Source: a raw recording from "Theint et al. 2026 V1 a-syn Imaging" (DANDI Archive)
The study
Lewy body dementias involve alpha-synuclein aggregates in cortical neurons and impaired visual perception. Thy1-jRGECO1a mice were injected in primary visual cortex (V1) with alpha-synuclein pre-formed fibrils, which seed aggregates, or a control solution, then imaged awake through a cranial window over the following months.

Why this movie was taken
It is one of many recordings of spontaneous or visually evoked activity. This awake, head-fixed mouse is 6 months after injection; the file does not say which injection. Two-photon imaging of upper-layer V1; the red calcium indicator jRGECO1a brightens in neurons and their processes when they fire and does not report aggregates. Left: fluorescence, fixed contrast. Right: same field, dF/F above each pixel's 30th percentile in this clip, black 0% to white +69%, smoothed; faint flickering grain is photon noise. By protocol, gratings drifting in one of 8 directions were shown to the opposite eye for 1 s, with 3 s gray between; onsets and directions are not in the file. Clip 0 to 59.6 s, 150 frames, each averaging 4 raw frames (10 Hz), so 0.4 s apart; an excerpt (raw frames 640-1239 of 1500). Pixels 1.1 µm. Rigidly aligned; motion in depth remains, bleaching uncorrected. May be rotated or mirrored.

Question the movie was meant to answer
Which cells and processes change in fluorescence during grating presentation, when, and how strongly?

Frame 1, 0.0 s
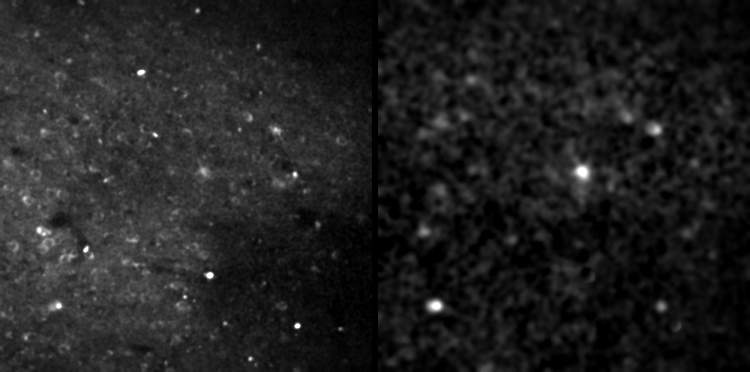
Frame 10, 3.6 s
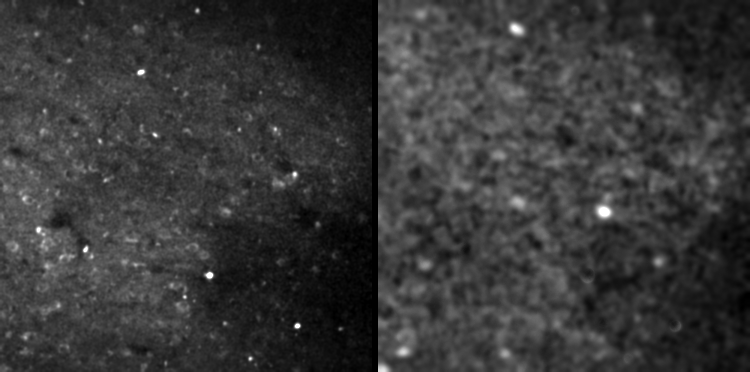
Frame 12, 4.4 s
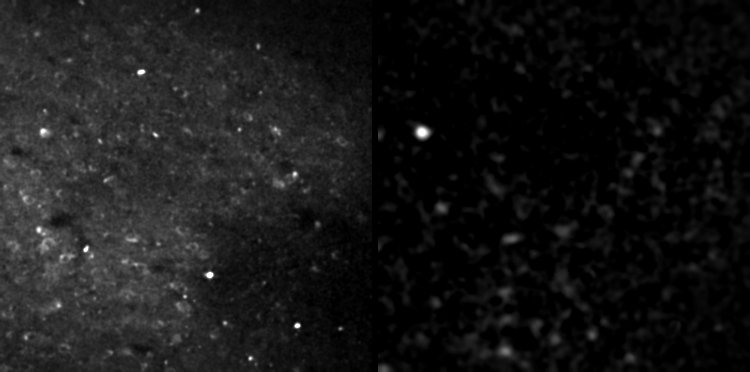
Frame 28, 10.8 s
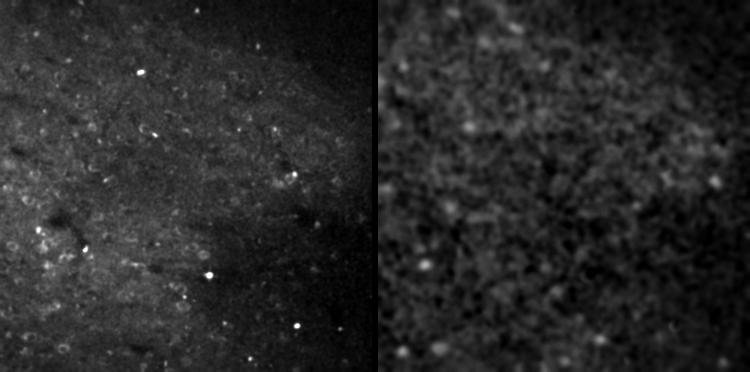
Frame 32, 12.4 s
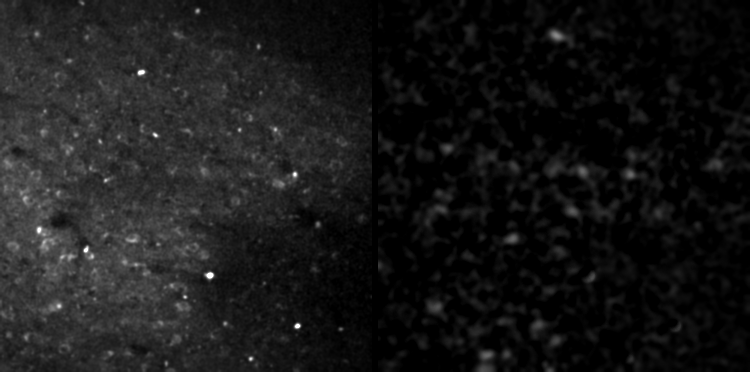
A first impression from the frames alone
Selective neurons repeat their firing pattern after 32 s, as expected if 8 directions are shown in a fixed repeating order at 4 s each. From the frames and notes, the late neuron bursts at 4.0, 16.0, 20.0, 36.0, 40.0 (weak), 48.0 and 52.0 s. The main bursts pair up as 4/36, 16/48 and 20/52 s, all 32.0 s apart; only the weak 40.0 s burst lacks a partner at 8.0 s. The centre and lower-left neurons fire together at 0.0, 11.6-12.0, 31.6-32.4 and 43.6-44.0 s, which also pair at about 32 s (0.0/32.0 and 11.6/43.6). An elongated source below the centre was noted at both 4.0 and 36.0-36.4 s. By protocol, 8 directions times 4 s is 32 s. The inference is that a repeating stimulus sequence may be readable from the cells themselves, so grating identity, which the summary called unreadable, may be recoverable up to an unknown starting direction. Caveats: the pattern was found post hoc, only two repeats fit in the clip, and other cells do not follow it (the strong neighbour at 20.4 s is not evident at 52.4 s, and the bottom-edge neuron fires in many cycles).

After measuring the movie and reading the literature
Visual neurons repeat their firing every 32 seconds
In this one recording of one mouse, the group of visual-cortex neurons active in each 4-second stimulus cycle came back eight cycles (32 s) later in all six cycle pairs that could be compared, as expected if eight grating directions were repeated in a fixed order, but the stimulus log that would prove this is missing and two other mice did not clearly show it.

What is missing comes first. The stimulus log and the full 150 s recording could not be read, so the order of the gratings is untested, and two other mice did not clearly show the effect. The claim concerns one clip of one mouse.

Neurons in mouse V1 prefer particular directions or orientations of a moving grating. If eight directions are shown in one fixed order, one every 4 s, each tuned neuron should repeat its pattern every 32 s.

The noticed pairs are real. The late neuron brightens at 4.0/36.0, 16.0/48.0 and 20.4/52.4 s, three of three main pairs, and the elongated source at 4.0/36.0 s, though its 44.4 s peak is unpaired. The centre and lower-left cells pair less evenly; the latter has an unpaired off-beat burst at 41.2 s. The neighbour at 20.4 s does not return.

The population agrees. Across 200 automatic regions, the response pattern resembles the one eight cycles later in six of six comparable pairs (mean .15), but not seven or nine cycles later (-.18, -.12). Correlation at 32 s is positive in 131 of 200 regions. Of 179 testable events, 79 are paired at 32 s (44%), against 28-33% at 12 and 20 s and 11-18% at other lags; 100 are not paired. The shuffle p is .004 after correcting for windows and lags, and .0002 without the named sources. Image shift, brightness and duplicated frames do not explain it, and no processing step has a 32 s period.

Three spontaneous clips show no excess of this size (contrast at most .11, against .30-.34 here). Of two other grating movies, rec_16235906 is no stronger than those clips and rec_16236005 shows none. Both are less locked to the 4 s cycle, so weak drive or a different order are both possible.

A fixed order read out by ordinarily tuned cells is the best explanation, about 85%. Against freshly randomised blocks, the same-order matching ranks second of 20,160. Still, the 32 s partner is the top match for only three of six cycles. The repetition is seen; the order, and tuning as its cause, are inferred. A 135-degree step is possible (about 40%), but detrending biases that test and lags 4 and 5 fit poorly.

The nearest opened paper, PMC8397766, already presents grating directions in order and finds stable responses. What is left is a clue for recovering labels in this file. It says nothing about alpha-synuclein: the injection is unknown and the channel does not report aggregates.

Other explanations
1) Order freshly randomised in each block, matching by chance: about 4%. Same-order assignment ranks 2nd of 20,160. A partly repeating pseudo-random order cannot be excluded, about 4%.
2) Post hoc pairing of a few cells: about 1%. Survives removal of the named sources, p=.0002, and window and lag correction, p=.004.
3) Motion in depth or shift repeating at 32 s: about 2%. Shifts at most 0.35 px, 32 s autocorrelation of shift .10 or less and of frame match .09, regression leaves .13; the worst frames are 43.6-44.4 s, and the excess remains without that pair. Depth motion is only measured by proxy.
4) Slow intrinsic or behavioural rhythm: about 3%. Lags 7 and 9 are negative; no comparable excess in spontaneous clips. Running and pupil were not available.
5) Processing: about 1%. Four-frame averaging, rigid alignment, a per-pixel 30th percentile and 8-bit contrast contain no 32 s operation; the effect is computed from the left panel. Frames are not duplicated (smallest 32 s difference 4.9 grey levels, adjacent mean 5.6). Excerpting could bias which partial sequences are seen but not create six matching pairs.

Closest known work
Nearest: PMC8397766 (opened): mouse V1 two-photon imaging, 8 repeats of 12 grating directions presented in order, with stable grating responses. Same: a fixed repeated sequence evoking repeatable responses. Differs: order declared, 12 directions, GCaMP6s, no pathology model. Left as new: only that the order may be inferred from the cells in this file without a log; no new biology.
PMC9981605 (opened): rotating versus random grating sequences; tests expectation with known, fast sequences.
PMC7092962 (opened): about half of superficial layer 2/3 neurons respond to gratings; fits the unpaired and unresponsive cells; no sequence inference.
PMC8643497 (only the opening seen in searches): cortical circuits in an alpha-synuclein seeding model; the opening says nothing on stimulus order.
PMC12324519 (source): could not be opened.

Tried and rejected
Cross-mouse alignment: rec_16235906's 8x8 matrix, aligned by absolute trial number, matched the main movie best at zero shift in 2 of 3 windows (.67, .60), but other shifts reach .64 and spontaneous clips .58, so not evidence; the naive p=.0006 is inflated by shared detrending structure. rec_16236005 aligned best at a different shift (.65 at shift 3).
rec_16235906 lag-8: z=2.4 with median detrending, but contrast .09-.12 equals spontaneous clips (up to .11), and undetrended pairs are negative in 5 of 6. rec_16236005: undetrended pairs 6 of 6 negative, dominated by slow drift.
Early-phase windows at clip offset 0 gave lag-8 of -.16 to -.19. With median detrending, lag-3 local contrast exceeds lag 8 in several main windows. Quadratic detrending raises lag-8 z in all movies, spontaneous up to 3.4. My first elongated-source coordinates were the wrong cell; corrected in checks. Full 1500-frame recording unavailable.

